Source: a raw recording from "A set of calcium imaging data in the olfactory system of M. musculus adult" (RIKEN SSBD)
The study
The authors use in vivo two-photon GCaMP imaging of sensory neurons, their axon terminals in glomeruli, and mitral/tufted cells, to compare activity during nasal airflow (natural breathing, artificial sniffing or continuous flow) and during odors at several dilutions.

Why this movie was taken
It is one trial of a series that pairs odors (acetophenone, guaiacol) with continuous or periodic airflow. This trial is labelled acetophenone 1:100 with continuous airflow in place of sniff pulses; the odor itself may be pulsed. Odor, dilution and airflow are read from file labels. The signal is inferred to come from mitral/tufted cell dendrites in glomeruli; no structure is labelled. Both panels show the same 509 x 24 µm strip, 0.66 µm per pixel. Top: GCaMP fluorescence (gray, fixed contrast, lightly smoothed). Bottom: dF/F against the mean of 47-52 s, blurred: black no change, red +30%, yellow +80%, white +150% or more, blue -25%, cyan -50%. 207 frames, 0.106 s apart, each the mean of 3 scans, cover 47.0-68.8 s of a 76 s recording. Stimulus times were not recorded; onset near 54 s is inferred from other sampled trials and is uncertain. Motion and bleaching are uncorrected, so small bright spots that shift can give false dF/F.

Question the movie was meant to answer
Does fluorescence along the strip change around the presumed odor time under continuous airflow, and if so where, in which direction and with what time course?

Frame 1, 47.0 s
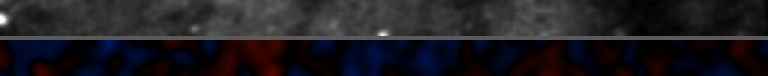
The strip probably crosses the glomerular layer of the olfactory bulb, where mitral and tufted cells spread their apical dendrite tufts. Each glomerulus collects axons from sensory neurons expressing one odorant receptor type; their glutamate depolarizes the tufts, calcium enters, and GCaMP brightens. Periglomerular and short-axon cells release GABA onto the tufts and axon terminals, so an odor can excite some glomeruli while calcium in others falls below its resting level. Breathing normally delivers odor in pulses, and many sensory neurons are also known to respond to airflow pressure itself. Here steady flow replaces the sniff pulses, so the trial asks what acetophenone evokes when airflow supplies no sniff rhythm.

At 47.0 s, well before the presumed odor, the tissue appears to be at its resting level. GCaMP gives a diffuse, mottled glow, as expected of densely packed fine processes, with patchy bright neuropil and a dimmer stretch near one end that may be sparsely labelled tissue or a gap between glomeruli. The two compact bright spots could be cell bodies, cut processes or autofluorescent debris. Departures from baseline are weak and of both signs; the broadest slightly raised and lowered patches could be ongoing activity, but noise or slight motion would look the same in one frame.

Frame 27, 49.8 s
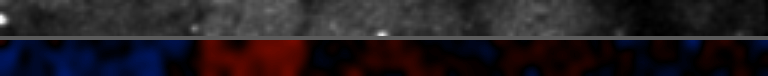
The tissue is still in the pre-odor period, but its resting calcium is not still: it fluctuates in blocks that probably correspond to individual glomeruli. By 49.8 s one domain about 70 µm wide, typical of a mouse glomerulus, brightens almost uniformly by roughly 10-15%, stopping at the darker seams that bound it. It was only faintly raised half a second earlier, and the broad neighbour on one side now sits below its mean. Other domains had brief, weaker rises at different moments, so this is not one shared signal. The compact bright spots stay put, which argues against sideways motion, though a small focus shift is not excluded.

Tufts in one glomerulus share sensory input and, in other work, are coupled by gap junctions and glutamate spillover, which would make them rise together. The drive could be spontaneous or airflow-related; these frames cannot tell. The raised patch at 47.0 s lay in this same domain, so ongoing activity now seems likelier than pure noise.

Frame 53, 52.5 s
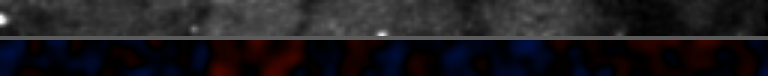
The glomeruli are still in the pre-odor period, and their resting activity comes in short, separate episodes. The domain that was raised at 49.8 s is back near its mean by 50.2 s and sits about 7% below it at 51.1 s, then is weakly and unevenly raised again at 52.5 s. A fall within half a second suggests that calcium entered in a brief burst and was quickly cleared.

At 51.6 s the next glomerulus-like domain, about 100 µm wide between dark seams, rises by roughly 8%, and by 52.1 s the rise is gone. Beyond its far seam, another domain about 70 µm wide has the largest episode, about 12% at 51.0 s, over within a frame or two. Separate timing in neighbouring domains supports local drive over a shared brightness change. The first domain and its broad neighbour differ clearly in sign at 49.8 s but only weakly at 51.1 s, so inhibition between them is no more than a guess. The low phases need not be inhibition, since the baseline mean itself includes these transients. Any odor response must outlast or exceed these fluctuations.

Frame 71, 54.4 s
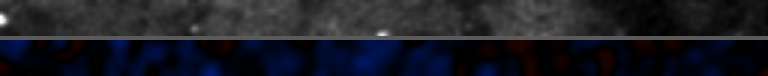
As the presumed odor time arrives, the glomeruli still show only brief, domain-sized calcium fluctuations, and none has begun a lasting response. The first domain, weakly raised at 52.5 s, loses that rise by 53.1 s, sits about 8% below its mean across its width for several frames around 53.7 s, and is nearly back by 54.4 s. Its 100 µm neighbour rises weakly at 53.8 and 54.1 s, then lies below its mean at 54.4 s. The domain beyond the far seam has another brief rise of about 10% near 53.0 s. These swings are no larger than the earlier ones, so none counts as odor-evoked excitation or suppression.

The first domain and its broad neighbour differ in sign again at 53.8 s, but both are low at 53.1, 53.5 and 54.1 s. This weakens the earlier suggestion of inhibition between them; partly independent inputs now seem likelier.

The silence does not rule out a response: odor must still travel to the nose and pass through the receptor cells' cAMP cascade, and the onset time is itself uncertain.

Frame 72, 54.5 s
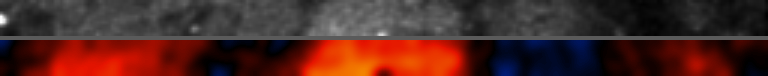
Two glomerulus-like domains now take in calcium together, the first rise that clearly exceeds the resting fluctuations. The roughly 100 µm domain goes from about 4% below its mean to about 40% above it in one 0.1 s step. The second responder is the broad neighbour followed before the odor; it averages about 20% and reaches 30% in places. The first domain, which lies between these two, barely changes. GCaMP brightens across the width of the larger domain but the compact spot at its edge stays put, so motion is an unlikely cause.

The shared onset in separate domains suggests an external drive, probably acetophenone reaching the nose: receptor axons would release glutamate, opening calcium routes across many tufts at once. A change in airflow could also do this, since stimulus times are unknown.

Across the seam, the other domain about 70 µm wide (from here the 70 µm domain) dips slightly, no more than at rest, so lateral inhibition is not established. A patch in the dim stretch rises about 15%, well beyond its resting scatter of about 2%, so it is probably responding too.

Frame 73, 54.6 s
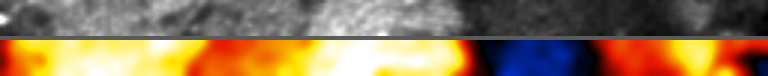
The odor-like drive is recruiting more of the strip, and calcium in the responding tufts is still climbing steeply. Within 0.1 s the roughly 100 µm domain goes from about 40% to 130% or more above its mean, near the top of the scale, while the second domain goes from about 20% to roughly 105-115%. Such a rise probably reflects strong glutamate release from sensory axons, with tuft spiking and spillover adding calcium.

The domain between them, nearly silent a frame ago, now rises about 30-60%. Scattered light may contribute, but the response stops sharply at the opposite seam, so later-recruited dendrites there seem likelier. In the dim stretch, a patch of neuropil brightens to nearly 90% above its mean, clearly visible in raw fluorescence, so it is a third responding site.

Only the 70 µm domain stays unexcited. It falls to about 12% below its mean, slightly deeper than its resting dips. Inhibition by interneurons is possible, but the dip must persist or recur with the response to support that.

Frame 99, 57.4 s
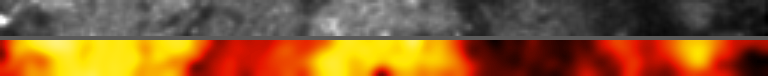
The odor-like drive comes as a regular train: calcium peaks at 54.7, 55.4, 56.0, 56.5 and 57.2 s, one wave every 0.6 s. In each, the 100 µm domain reaches at least 140% above its mean and falls to 40-55% before the next; at 57.4 s it is on a falling limb, at about 75%. The second domain and the patch in the dim stretch keep the same beat. So fixed a period points to paced glutamate release from sensory axons, probably odor pulses, though regular breathing is not excluded. Mitral and tufted cells can follow much faster odor fluctuations (PMC9145232). The floor stays raised because each wave arrives before calcium has cleared.

The domain between them rises about 0.1 s after the 100 µm domain, which argues against its signal being mainly scattered light. Its peaks shrink from about 105% to 50%, so its drive adapts or meets growing inhibition.

The 70 µm domain alternates with its neighbours. It dips to about -17% at the first peak and -10 to -13% at later ones, and in the troughs climbs from about rest to 15% above it. Recurrence with the peaks favours phasic interneuron inhibition, though input of opposite phase remains possible.

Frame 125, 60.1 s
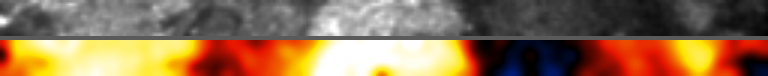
The odor-like drive keeps its beat, and the 70 µm domain keeps swinging in antiphase. Five more waves peak at 57.8, 58.3, 59.0, 59.6 and 60.1 s, still 0.6 s apart. The 100 µm domain reaches about 140% each time with almost no decline and falls to 35-50% between, while the second domain's peaks have eased from about 140% to 115-125%. Tufts that clear this much calcium within about 0.3 s must be receiving interrupted input, and sensory axons must be releasing glutamate afresh for every wave.

The domain between them peaks at only 40-47% and returns almost to its mean in each trough, so the responding tufts' raised floor is local to them.

The 70 µm domain dips at every peak, but now only to about -6 to -9%, and in the troughs rises to 15-22% above its mean. Repeated reversal strengthens the case for phasic GABAergic inhibition, with release or rebound between waves, and argues against bleaching or a shared brightness change. The upward shift of both its dips and its crests suggests inhibition that weakens with repetition or excitation that accumulates. Independent input of opposite phase could look the same.

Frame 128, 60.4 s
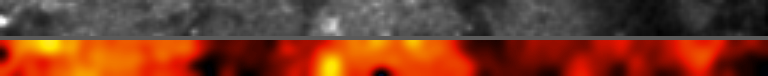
The responding glomeruli enter another trough, and the 70 µm domain reverses with them. The 100 µm domain starts falling first, from about 140% above its mean to 125% at 60.2 s, 80% at 60.3 s and 47% at 60.4 s. The second domain peaks one frame later, near 115%, and drops to about 48%. It has trailed the larger domain by about 0.04 s in the earlier waves too, so this is a constant latency, perhaps from slower sensory input, and so far the trough is no deeper than the others.

The 70 µm domain is lowest at 60.2 s, at about -7%, then reaches roughly +5% and +15% in the next two frames. It recovers while its neighbour is still about 80% above its mean. If GABA causes the dip, its release must follow ongoing input, not the slowly clearing calcium GCaMP reports. Delayed excitation or rebound could also produce the rise.

A compact structure about 10 µm across inside the 100 µm domain, separate from the spot at the strip's edge, is still near 70% at 60.4 s while its surroundings are at 45%. Its size fits a juxtaglomerular cell body or thick dendrite that holds calcium longer.

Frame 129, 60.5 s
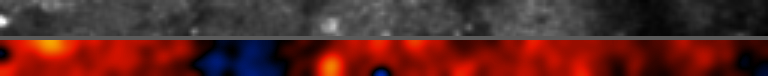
The wave train appears to stop. At this point in every earlier cycle the 100 µm domain had already begun its next steep rise, but now it keeps losing calcium, from 47% to about 21% above its mean, and the second domain does much the same. The sensory axons have probably not released their next burst of glutamate. This trough is deeper than any before, so the earlier 35-55% floors were set by the next wave arriving before clearance finished, more than by sustained drive.

The 70 µm domain still moves the other way, rising from about 15% to 22%, as high as its tallest crests during the train. Rebound after inhibition or delayed excitation both remain possible.

The domain between the responding glomeruli slips just below its mean overall, with the deepest part about 10-15% low. Delayed inhibition could do this, but one dip of this size may be resting fluctuation.

The compact structure inside the 100 µm domain falls from about 70% to 40%, keeping roughly 20% more than its surroundings. That could mean slower clearance or simply a higher starting level.

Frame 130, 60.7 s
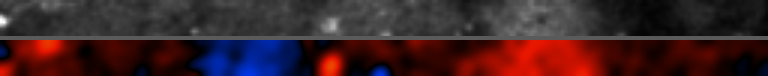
The responding tufts have now lost nearly all their odor-evoked calcium: in one step the 100 µm domain and the second domain drop from about 21-23% to roughly 8% above their means. The missing wave is overdue, which supports a real end or long pause in phasic input. Each step takes a larger share of the remaining rise, as expected if calcium is clearing toward a level below the pre-odor mean rather than toward it. Loss of resting input or inhibition after excitation could lower that level.

The domain between these two now sits about 12% below its mean, with its deepest part near -20%. That is deeper than its resting dips, making a resting fluctuation less likely and delayed inhibition more plausible.

The 70 µm domain reaches about 26%, its highest value yet, and visibly brightens in raw fluorescence. It keeps rising as its neighbour nears rest, so these tufts probably receive active excitation, whether rebound or their own delayed input.

The compact structure remains near 30% while its surroundings are at 5%, which favours slow clearance there.

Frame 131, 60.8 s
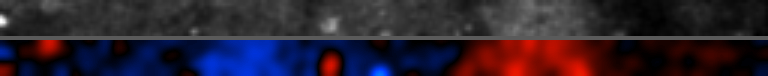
The responding tufts now fall through their resting calcium level. The 100 µm domain and most of the second domain go from about 8% above their means to 2-3% below, while the domain between them reaches about -16%. Clearance alone should stop at rest, so an undershoot would fit inhibition after excitation or a loss of resting input. In the two responders, however, it is still small enough to match pre-odor dips, and the baseline mean itself includes resting transients.

The 70 µm domain stops rising and eases from about 26% to 21%, so its delayed excitation has probably peaked or levelled off. For once it moves the same way as its neighbours, but the change is no larger than its resting scatter. The patch in the dim stretch falls too, from about 8% to 4%; because it was excited in every wave, this is its own calcium clearing, not a shared brightness change.

The compact structure drops from about 30% to 18%, but stays raised while the surrounding tufts lie below rest, further supporting slow clearance there. One patch of similar size in the second domain also remains near 20%, so its calcium is not emptying uniformly.

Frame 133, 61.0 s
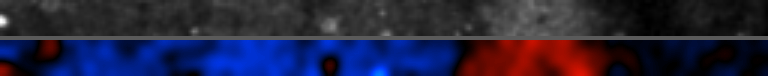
The responding tufts sink further below resting calcium, and the undershoot now spans both odor-driven glomeruli and the domain between them. The 100 µm domain goes from about 3% to 7% and then 13% below its mean, the second domain to about 10% below, while the domain between them barely changes at about -18%. These values are deeper than any dip the same domains showed before the odor, and here they occur together. Ongoing resting activity has probably been cut across the group, by inhibition after excitation or by a pause in sensory input. The patch in the dim stretch has emptied as well and is just below its mean.

The 70 µm domain stays about 14-18% above its mean, with only frame-to-frame wobble, so a general loss of brightness cannot explain the undershoot. Its tufts keep some drive, or clear calcium slowly, while their neighbours are quiet.

The compact structure falls from about 18% to its mean, emptying several frames after its surroundings. The raised patch in the second domain also fades, to about 9%, consistent with local late clearance.

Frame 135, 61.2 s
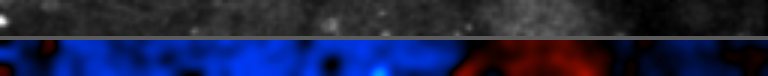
The excited group settles into its undershoot while the 70 µm domain stays above rest. The 100 µm domain and second domain sink slightly further, to about 17% and 13% below their means, approaching the domain between them at about -20%; the patch in the dim stretch, excited with them before, is now about 6% low. This has lasted several frames, spans the whole group and exceeds every pre-odor dip, so it is probably a real suppression. Inhibition or a pause in sensory input could maintain it.

The 70 µm domain is about 11% above its mean at 61.1 s and 9% at 61.2 s, lower than two frames ago. The change is only about twice its usual frame-to-frame scatter, so these frames cannot show whether its delayed excitation is ending. If it had risen only because inhibition from active neighbours lifted, it should stay high while they are quiet; a transient rebound burst should fade.

No new wave has started about 1 s after the last peak, when one had been coming every 0.6 s; whether the odor has ended remains open.

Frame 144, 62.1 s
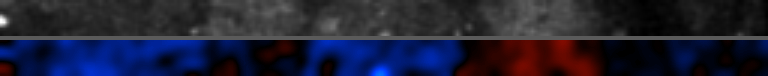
The suppression is lifting unevenly: the domain between the two odor-driven ones returns to resting calcium first. It goes from about -20% at 61.2 s to roughly -13% by 61.4 s, holds, then nearly reaches its mean at 62.1 s with small patches slightly above. GCaMP brightens in raw fluorescence across about 65 µm between sharp borders, as this domain did on its own before the odor, so it is probably its own glomerulus. It was also the first to fall below rest, so its inhibition, or pause in resting input, seems to run on its own clock. The 100 µm and second domains recover much less, to about 11% below their means, and no wave has come for 2 s, so odor drive has probably weakened or stopped.

The 70 µm domain is about 17% above its mean at 61.4 s and then wavers between roughly 8% and 17%, no more than its scatter at rest. More than 1 s of raised calcium fits continued drive better than a single rebound burst. In other work, some juxtaglomerular neurons respond specifically at odor offset (PMC3578271), so an offset response is one candidate.

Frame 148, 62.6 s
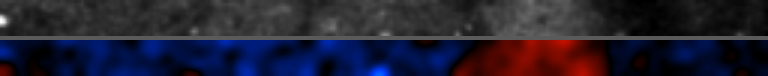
The 70 µm domain holds its raised calcium while its neighbours stay suppressed. Its tufts sag to about 7% above their mean at 62.3 s, then return to roughly 15-17% in one frame and are still there at 62.6 s. Steps of this size are at the upper end of what the same domain did at rest, so the return need not be a new response; it may be ordinary fluctuation on a raised plateau. Because calcium has now stayed up for about 2 s, several times longer than the responding tufts took to clear theirs, some continuing entry is likely. No odor wave appears elsewhere, so this domain is probably driven by its own sensory input or an offset response, with reduced inhibition perhaps helping; the frames cannot separate these, or odor from airflow.

The domain between the odor-driven ones slips from its mean back to about -10% by 62.5 s and -8% at 62.6 s. Its rise at 62.1 s was therefore a brief episode, as at rest, on top of lowered calcium.

The 100 µm and second domains are slightly less depressed, near -8% and -6%, so suppression is easing slowly, but neither has regained rest.

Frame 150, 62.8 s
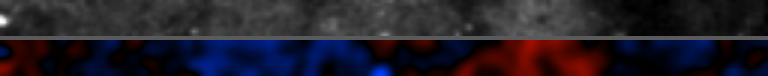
The suppression lifts in the second domain over 0.2 s while the domain beside it stays depressed. The second domain starts about 6% below its mean, and most of it is at rest by 62.8 s, with small patches toward its outer end slightly past their means. The 100 µm domain recovers only in part: the half nearest the 70 µm domain reaches its mean, while the other half stays near -6%, closer to the -8% of the domain between.

Such patchiness differs from the broad, steep odor waves, so this probably reflects resting input returning or inhibition fading, not a new odor response. The changes are no larger than resting fluctuations, and a similar recovery in the intervening domain reversed earlier, so this one must persist to count as an end to suppression.

The 70 µm domain eases from about 15% to 11% and becomes less uniform, within its usual scatter, and it stays raised, so its separate drive probably continues.

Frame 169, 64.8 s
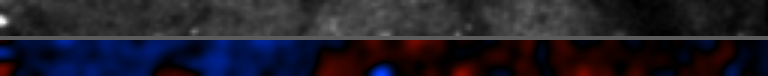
The 70 µm domain loses its separate excitation, and the strip drifts back toward small, domain-by-domain resting fluctuations. Its tufts stay about 10% above their mean until 63.2 s and are close to rest by 63.4 s. Afterwards they show one short, domain-wide rise of about 13% at 64.6 s, like their brief episodes before the odor. The plateau's end suggests its input stopped or was inhibited. Having outlasted the emptying of the other domains by about 2.5 s, this excitation fits a slow, late input better than a brief rebound, though its source remains unknown.

The 100 µm domain slips to about -6% at 63.1 s but regains its mean by degrees, lying about 3% above it at 64.8 s, with a sharp border at the seam. The second domain holds near rest, rises briefly to about 6% at 64.6 s, then sinks to -6%; the domain between varies between rest and -8%. Suppression has therefore largely lifted in the 100 µm and second domains, but in the one between, residual inhibition, resting fluctuation and bleaching cannot be separated. No odor wave has come for over 4 s, so the odor drive has probably ended.

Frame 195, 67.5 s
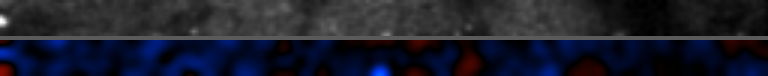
The strip has returned close to its pre-odor state: calcium in most glomerulus-like domains drifts about 5% around rest, largely on its own schedule, and no odor wave appears. The second domain is slightly raised at 65.3 s, lies near -6% at 66.2 s and is back by 66.6 s. The domain between the odor-driven ones does nearly the opposite, near its mean at 66.2 s, then about -7% at 66.6 s and -12% at 66.9 s, and back at 67.1 s. These repeated recoveries argue against lasting strong suppression or substantial bleaching of the neuropil, although this domain still averages about 5% below its mean. The 100 µm domain is mostly slightly raised, up to about 7% at 66.4 s, and the 70 µm domain shows only weak, patchy rises. At 67.5 s most domains dip together, but too weakly to count as a new response.

The bright spot at the strip's edge stays roughly 20-25% below its mean while its surroundings are near rest. Other small spots have shifted by 1-2 µm toward that edge since before the odor, so part of it has probably left the strip; this is not calcium.

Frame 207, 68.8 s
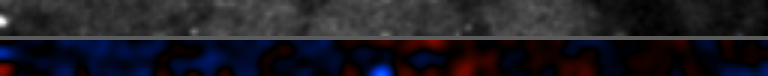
The glomeruli stay in resting activity to the end of the excerpt, each domain drifting on its own schedule with no new odor wave. The shared dip at 67.5 s breaks up by 67.7 s: the 100 µm domain turns slightly positive and stays mostly so, at about 2-4%, until 68.4 s. The second domain is briefly raised by about 2% at 68.5-68.7 s, as the 100 µm domain returns to rest. The 70 µm domain stays within a few percent of its mean.

The domain between the odor-driven ones is low most of the time, about -4 to -10%, easing at 68.8 s. Its border with the slightly raised 100 µm domain points to local input or inhibition, though mild residual suppression or bleaching there is not excluded. The spot at the strip's edge remains about 23% low, as expected if the tissue has not shifted back.

Overall, steady airflow did not prevent wave-like excitation: ten waves, probably odor-driven, came 0.6 s apart in two large domains and a patch of the dim stretch, with a weaker, adapting copy between them and antiphase, then later, excitation in the 70 µm domain. So regular a rhythm points to paced odor delivery more than to irregular resting activity, but the frames carry no record of the pacing.

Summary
In the olfactory bulb, sensory axons excite mitral/tufted dendrites in glomeruli, while local interneurons inhibit them. Calcium entry brightens GCaMP. Until 54.4 s, glomerulus-like domains along this strip showed brief fluctuations of about 5-12%, largely on separate schedules. At 54.5 s two domains and a patch of the dim stretch took in calcium together, and by 54.6 s the two exceeded 100% above baseline. Ten waves followed at a strict 0.6 s interval, from 54.7 to 60.1 s, probably from renewed glutamate release each time. The 100 µm domain hardly declined, at about 140% per wave with 35-55% between. The domain between the two rose about 0.1 s later and adapted, from about 105% to 40%. The 70 µm domain alternated with them, dipping at each peak (from -17% at first to about -7%) and rising in troughs (to about 22%), which fits interneuron inhibition. When the eleventh wave failed to come, the excited group emptied within about 0.4 s and by 61.2 s lay 13-20% below its mean, while the 70 µm domain reached about 26% and stayed 10-17% up, with dips, until 63.2 s. By 64-68.8 s mostly resting fluctuations remained, with the intervening domain about 5% low.

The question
Yes, calcium clearly changes near the presumed odor time. Frames 54.5-54.6 s show abrupt increases in two domains and the dim-stretch patch, weaker recruitment between them and a dip in the 70 µm domain. The increases repeat every 0.6 s until 60.1 s; frames 60.7-63.4 s show the later undershoot and the opposite, delayed rise. Two other continuous-airflow trials of the series (one acetophenone, one guaiacol) show the same ten waves, antiphase domain, undershoot and late rise. A trial with periodic airflow has a 0.6 s rhythm before the odor as well; here none is detectable then. So steady flow removed the sniff rhythm, and the later rhythm is probably imposed with the odor, most simply by odor pulses. Mitral/tufted cells can follow far faster odor fluctuations (PMC9145232). Without stimulus times, an odor-free trial or a breathing record, the cause remains an inference.

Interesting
1. The 70 µm domain dips at its neighbours' peaks, drifts upward during the train, then outlasts them by about 2.5 s. The pattern is secure, since it recurs in ten waves here and in three other trials; the mechanism is not. Lateral inhibition is selective, with about 5% of surrounding glomeruli inhibiting a given cell on average (PMC6367436), and opposite-phase sensory input or an odor-offset response (PMC3578271) could contribute. Blocking GABA receptors locally while imaging axon terminals and tufts separately would test it.

2. The excited group, including the adapting domain between, stays below rest for about 2 s. Bleaching is unlikely to be the main cause, because most domains recover. The tissue shifts by 1-2 µm between about 55 and 61 s, but the shift persists while the undershoot fades. In the periodic-airflow trial the 100 µm domain hardly follows the airflow rhythm until about 62 s, which suggests inhibition or receptor-neuron adaptation. Glutamate imaging and blank trials would separate these.

3. A compact structure about 10 µm across in the 100 µm domain is still about 30% up at 60.7 s while its surroundings are near rest, and a similar patch in the second domain does the same. They may be cell bodies or thick dendrites clearing calcium slowly; confidence is moderate. They are separate from the spot at the strip's edge, whose lasting deficit is explained by the tissue shift. A z-stack and motion-corrected repeats would test this.

